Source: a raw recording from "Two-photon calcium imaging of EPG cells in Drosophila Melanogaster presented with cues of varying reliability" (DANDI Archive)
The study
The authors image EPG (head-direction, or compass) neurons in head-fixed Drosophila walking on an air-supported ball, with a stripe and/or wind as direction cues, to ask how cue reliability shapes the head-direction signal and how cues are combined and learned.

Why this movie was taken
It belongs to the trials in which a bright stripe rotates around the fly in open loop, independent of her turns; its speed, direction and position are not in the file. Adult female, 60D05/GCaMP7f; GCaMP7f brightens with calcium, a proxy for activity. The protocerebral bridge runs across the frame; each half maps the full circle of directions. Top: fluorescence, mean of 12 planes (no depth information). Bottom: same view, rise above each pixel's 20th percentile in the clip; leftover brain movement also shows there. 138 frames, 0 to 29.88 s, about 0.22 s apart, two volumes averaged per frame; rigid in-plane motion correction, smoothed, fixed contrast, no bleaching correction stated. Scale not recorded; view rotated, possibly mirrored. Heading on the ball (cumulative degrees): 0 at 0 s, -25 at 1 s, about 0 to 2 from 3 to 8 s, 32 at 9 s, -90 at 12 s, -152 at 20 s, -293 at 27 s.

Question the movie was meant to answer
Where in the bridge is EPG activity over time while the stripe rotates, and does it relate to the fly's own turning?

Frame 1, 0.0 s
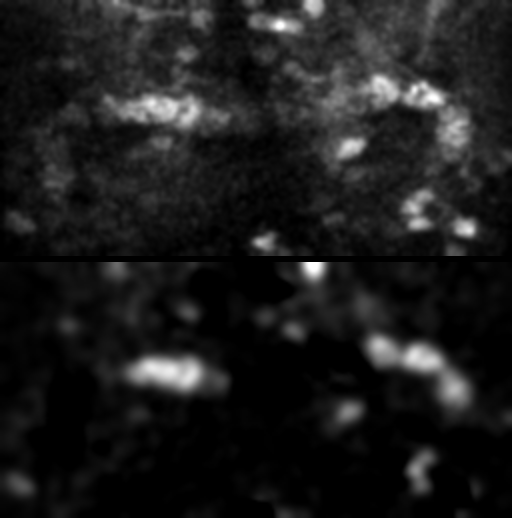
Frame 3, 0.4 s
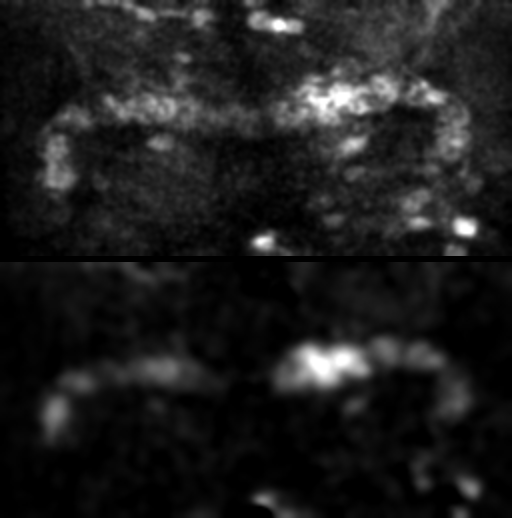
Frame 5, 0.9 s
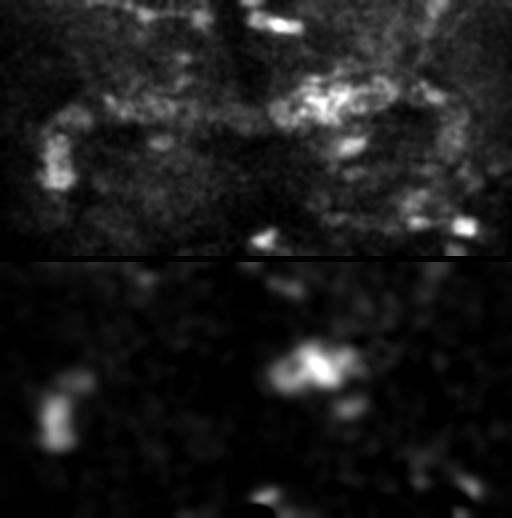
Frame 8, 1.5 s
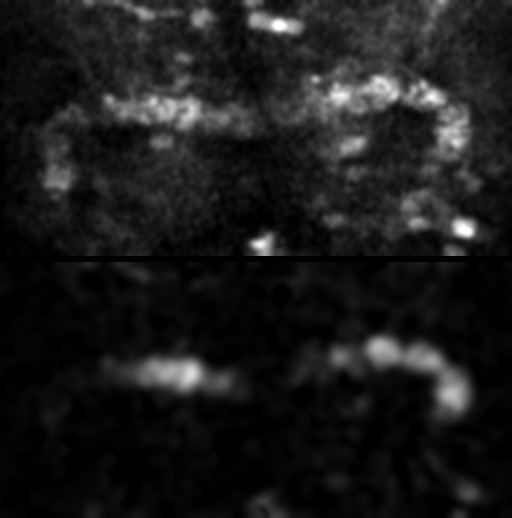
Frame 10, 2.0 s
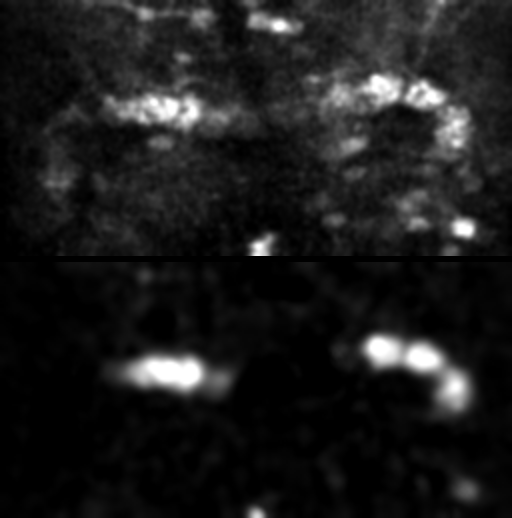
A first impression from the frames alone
The compass rhythm stays fixed while the fly turns almost 300 degrees. Seen: the kymograph shows 16 evenly spaced visits to the inner glomeruli of one half, about 1.94 s apart, through both the still period (3 to 8 s) and the turning afterwards (heading 32 degrees at 9 s, -90 at 12 s, -293 at 27 s). Established: PEN neurons normally add the fly's own turning to bump position. Inference: an outside cue, probably the rotating stripe acting through ring neurons, captures position, and self-motion shifts it little or not at all. Simple addition of heading to a steady drive would have advanced or delayed the pulses visibly during the 9 to 12 s turn. What needs explaining is why self-motion leaves so little trace: saturation by visual input, or down-weighting of PEN input during conflict.

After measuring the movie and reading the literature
Fly compass beat hardly shifts during turns
In this one recording of a tethered fly with a bright stripe circling her, compass-cell activity kept a steady beat of about 1.94 seconds whether she stood still or turned almost 300 degrees, as expected (though not directly tested, because the stripe's position is missing) if the stripe sets the compass.

Compass (EPG) neurons carry a bump of activity whose place in the protocerebral bridge stands for heading. Both the fly's turns and visual landmarks move it. Here a bright stripe circled the fly regardless of what she did. The stripe's position is not in the file, so its control of the bump cannot be tested directly; what follows is the bump against the fly's turning.

The first reader's observation holds. All 16 pulses keep an interval of 1.938 s (SD 0.028 s), 1.943 s in the mostly still first nine seconds and 1.958 and 1.941 s during later turning. Bump phase has a heading gain of 0.010 +- 0.090, or 0.008 +- 0.123 by a second estimator. When I rotated the recorded pattern by her heading, the two recovered 0.84 and 0.96, and shifting or stretching the heading trace kept the real gain between -0.083 and 0.086. Ordinary addition is excluded; a gain of 0.2 is not.

Of the four other stripe movies, three show a strong rhythm (3.88, 3.82 and 1.90 s) and one a weak one. Counting the main movie, gain 1 is excluded in three of five (two flies); in two the control fails. In rec_15982047 only one of two estimators passes, and rec_15982073 allows up to 0.40 if the timing is off. A wind movie has 0.3 to 3.5% of its power at these frequencies. Light leak, saturation and repeated frames are unlikely, and averaging of planes or volumes cannot create a period.

The best reading is landmark dominance. The periods lie near the 90 and 180 deg/s in Methods, though 1 to 5% fast. The reader asked for saturation or down-weighting of self-motion input. Neither is required: a strong position cue pulls the bump back continuously, so net turning of about 11 deg/s beside 185 deg/s should leave only a small lag. That is inference; ring neurons and PEN neurons were not imaged. Visual dominance is known: PMC9286743 cites Seelig and Jayaraman 2015 for it. The source paper's Extended Data Fig. 7 uses such open-loop trials but could not be viewed. What is left is a number from one trial.

The fixed pulse hides a varying path: some cycles circulate, others bounce or dissolve and re-form. Still windows circulate less in four of four movies that have them, but the measure does not follow speed (mean r 0.08, p 0.23), and non-winding cycles occur during turning. It is a weak lead.

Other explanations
1. Active suppression or saturation of PEN input during conflict (about 10%): compatible, but these EPG-only data cannot test it. 2. Self-motion added with gain near 1 (under 2% in this movie): injected gain 1 is recovered at 0.84 to 0.96 and the real gain is 0.01 under every timing shift. 3. Small gain, up to about 0.2 (about 30%; compatible with the best explanation): within error; rec_15982073 allows up to 0.4. 4. Intrinsic oscillation (about 5%): the same fly shows 1.95 and 3.88 s on different trials, and the wind movie has almost no power at these frequencies, though it is another fly. 5. Stripe light leak, motion, repeated frames or saturation (under 1%): off-bridge power is 3 to 9% of its variance at this frequency, no repeated frames and 0.09% saturation, and the pattern moves along the bridge. Projection and averaging: the 12-plane mean and averaging of two volumes blur depth and time but keep about 9 frames per cycle and cannot create a period; per-pixel baseline scaling was avoided by using the top panel. Averaging and GCaMP decay can, however, make a fast circulating bump look like jumping. Excerpt: the whole 276-volume recording is shown.

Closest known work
Nearest: PMC9286743 (opened): cites Seelig and Jayaraman 2015 for visual input, whenever available, controlling bump location more strongly than self-motion. Same in kind; it is a secondary citation and a model, not a fast open-loop stripe. PMC12321575 (opened): source paper, same dataset; visual cue against self-motion under inverted gain; no open-loop regression of bump on turning found in the passages read. PMC11365315 (opened): models a ring tracking a moving cue and cites the 2015 experiments at different gains. PMC5328262 (opened): model of landmark and motion integration. PMC5440168 (opened; no passage matched): PEN velocity integration. PMC4704792, tried as the 2015 original: not available. Left as new: only a number, a heading gain near zero at about 185 deg/s in one trial.

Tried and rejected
Winding counts from a single decoder: PVA and PCA disagree in both fly 63 movies. Gating of winding by turning: see novel case. Winding direction set by turning direction: net signs match, but there are 3 flies and unknown stripe direction, so optomotor following cannot be separated. Wind movie as a quantitative gain-1 control: velocity correlation weak (r at most 0.30), so there is no biological gain-1 control, only the injected one. Drop of bridge brightness around 4-9 s (about 95 to 63 at most): not pursued.

